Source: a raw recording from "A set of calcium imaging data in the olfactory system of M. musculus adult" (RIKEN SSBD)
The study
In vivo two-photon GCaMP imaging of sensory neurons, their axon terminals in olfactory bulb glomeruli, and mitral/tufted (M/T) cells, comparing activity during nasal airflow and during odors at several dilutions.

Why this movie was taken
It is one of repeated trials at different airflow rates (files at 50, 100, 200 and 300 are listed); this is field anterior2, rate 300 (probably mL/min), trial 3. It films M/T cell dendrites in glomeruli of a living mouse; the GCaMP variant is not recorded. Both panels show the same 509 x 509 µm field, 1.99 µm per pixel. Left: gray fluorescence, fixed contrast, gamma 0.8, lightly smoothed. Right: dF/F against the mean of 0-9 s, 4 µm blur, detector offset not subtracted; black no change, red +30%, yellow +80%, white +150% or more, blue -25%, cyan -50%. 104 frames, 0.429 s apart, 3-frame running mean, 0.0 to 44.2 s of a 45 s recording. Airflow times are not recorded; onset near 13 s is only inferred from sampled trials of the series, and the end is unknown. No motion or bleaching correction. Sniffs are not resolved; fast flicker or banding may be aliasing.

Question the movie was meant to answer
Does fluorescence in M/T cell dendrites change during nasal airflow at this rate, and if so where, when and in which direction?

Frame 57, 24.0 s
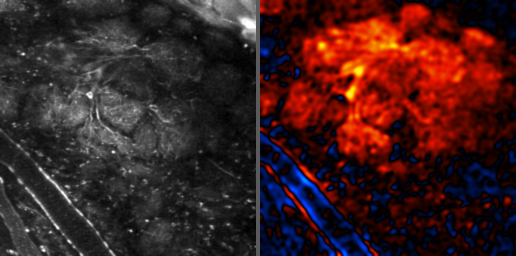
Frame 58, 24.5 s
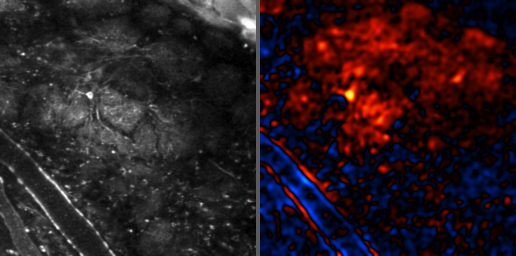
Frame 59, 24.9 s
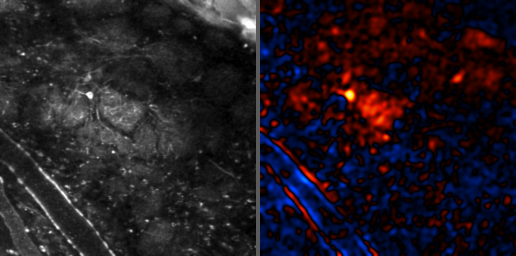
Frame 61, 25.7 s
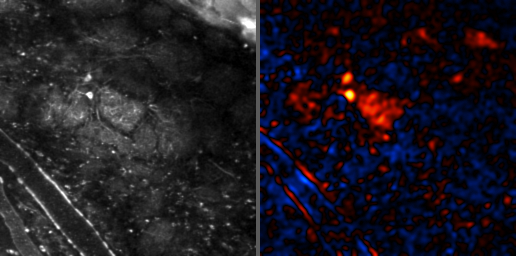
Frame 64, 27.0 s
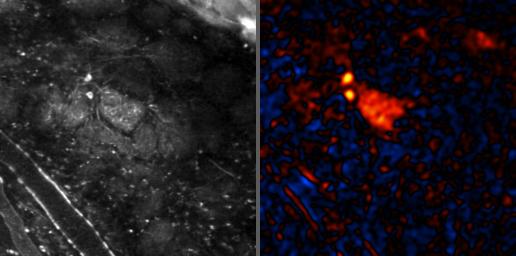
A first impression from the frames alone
A weakly driven glomerulus keeps its calcium raised about nine seconds after its neighbours fall silent. Frames: the largest glomerulus is among the least responsive during the main response (peak about 65% while neighbours reach 100-150%). From 24.5 s it stands alone with a sharp border at about 20-33% until about 32.6 s, then falls in two steps to near baseline by 36.5 s. It dips to about 17% at 26.2 s and rises again, which residual calcium or slow GCaMP unbinding would not do. Established: M/T tufts receive intraglomerular and interglomerular inhibition as well as sensory input. Inference: its own drive may have been partly masked by inhibition and unmasked when neighbours stopped, or its sensory axons may have a slow or OFF response. The earlier summary says both other trials at this rate repeat it and that it is nearly absent at 50 and 100; this movie cannot show that.

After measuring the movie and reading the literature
One glomerulus stays active after airflow responses end
In one imaged field of a mouse's smell centre, one processing unit stayed active, or became active again, for several seconds after its neighbours stopped responding to nasal airflow, in all six recordings with a known airflow rate; why is not known.

First, what could not be tested: the cause. No sensory terminals, inhibition, breathing, valve times or structural channel are recorded, and all movies show one field.

Nasal airflow lights up many glomeruli here. At rate 300 the surround collapses by about 24.5 s. The central glomerulus does not: it averages 0.21 in f59-62 and 0.27 in f64-76 with the ring at zero, and is back near baseline at f86. The late elevation occurs in 6 of 6 verified movies, each time above all 224 comparison tiles. It is about 0.26 at 300 (n=3), 0.12 at 200 (n=2) and 0.04 at 100 (n=1). A seventh folder, presumed rate 50, has only a small earlier excess.

Is it lingering calcium? At 200 and 100 the glomerulus falls near baseline and then rises more than any tile, in 3 of 6 movies, which slow decay cannot do. At 300, including the main movie, the rise is real in window means but 3 to 17 of 224 tiles rise as much, and the seventh folder falls in that window. The first reader's argument from the 26.2 s dip is therefore weak in this movie and is carried by the others.

Processing is an unlikely source. The running mean and blur are much shorter and smaller than the event, and gray and colour panels agree. In-plane shifts were at most 0.2 pixel late and larger during the main response. Axial shift was not measured directly, but neighbours stayed flat.

The first reader did not mention the cells. A soma at the glomerulus's corner, with a thin process reaching it, re-brightens in 7 of 7 decoded movies, weakly at 100, 3.0-4.7 s after the ring falls. That it belongs to this glomerulus is inference, and its correlation with the glomerulus is only 0.34-0.47 outside the 300 trials. Two lower patches also switch on late, so the glomerulus is not unique.

Release from inhibition or rebound, and a slow or OFF response of its own sensory input, are about equally likely. The interpretation is supported only in rejecting pure residual calcium.

The nearest paper opened, PMC3578271, found OFF responses to odours in 3% of responding juxtaglomerular cells and 2% of glomerular regions. What is left as new is airflow as the stimulus, an M/T signal and a repeated, rate-graded course. The probable source paper was unavailable. Varied airflow duration, terminal imaging and local GABA-receptor block would decide.

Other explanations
1. Slow or OFF drive in this glomerulus's own sensory axons, or returning breathing-driven input. For: specific to one unit, graded size. Against: nothing in these movies, which film M/T signals only. About 40%, equal to the leading cause.

2. Centrifugal or arousal-related activation. For: timescale of seconds. Against: a few sharply bordered units. About 7%.

3. Slow calcium clearance or indicator unbinding. For: at 300 the trace runs on from the main response and its rise is matched by 3-17 of 224 tiles. Against: at 200 and 100 it falls close to baseline then rises beyond every tile. About 5% as whole cause; a contribution at 300 is not excluded.

4. Focus shift, haemodynamics or motion. For: vessel darkening and sub-pixel shifts; no structural channel, so axial shift is not directly measured. Against: shifts are largest earlier and neighbours stay at baseline. About 5%.

5. Out-of-focus glow or bleed from the somata. Against: the eroded core excludes them and shows internal texture. About 3%.

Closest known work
Nearest: PMC3578271 (passages opened). In vivo two-photon imaging of mouse juxtaglomerular neurons with synthetic dyes; 3% of responding cells and 2% of 91 responding glomerular regions gave OFF responses to odours, and the cell OFF response moved with stimulus offset. Same: OFF responses in juxtaglomerular cells and occasional glomeruli. Left as new: airflow instead of 2 s odour pulses, an M/T signal, a several-second course repeated and graded by rate in one glomerulus.

PMC8059884 (passages opened): glutamate input onto M/T dendrites sometimes returns slowly to baseline after odour offset. Same: glomerulus-specific outlasting activity. Differs: glutamate sensor, odours.

PMC13116878 (passages opened): cites airflow-induced responses of sensory axons in about 50% of glomeruli with receptor-specific amplitude. Differs: no after-activity in the passages read.

PMC11908152 (passages opened): intra- and interglomerular inhibition shape M/T responses to concentration. Differs: no offset result in the passages read.

Balu and Strowbridge 2007, rebound discharges in mitral cells: reference title only, not read.

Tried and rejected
Single smooth decay as the whole account: rejected at 200 and 100, not decisively at 300. Lateral shift: rejected as main cause; axial shift only indirectly. Display or averaging: the 3-frame running mean (about 1.3 s) and 4 µm blur are far smaller than a late phase of roughly 9 s and a 77 µm patch, and the gray panel agrees. Baseline choice cannot create a rise within a trial. Saturation: negligible late. Single-trial accident: rejected. One-frame dip as proof of a rise: not accepted. 'Stands alone': rejected; two somata, a NE patch with a slow tail and two lower patches are also active. 'Nearly absent at 50 and 100': changed to small. Constant lag: changed to 3.0-4.7 s. The automatic glomerular trough search at 100 and presumed 50 began on the main response's tail and was uninformative. View of folder other7 failed.

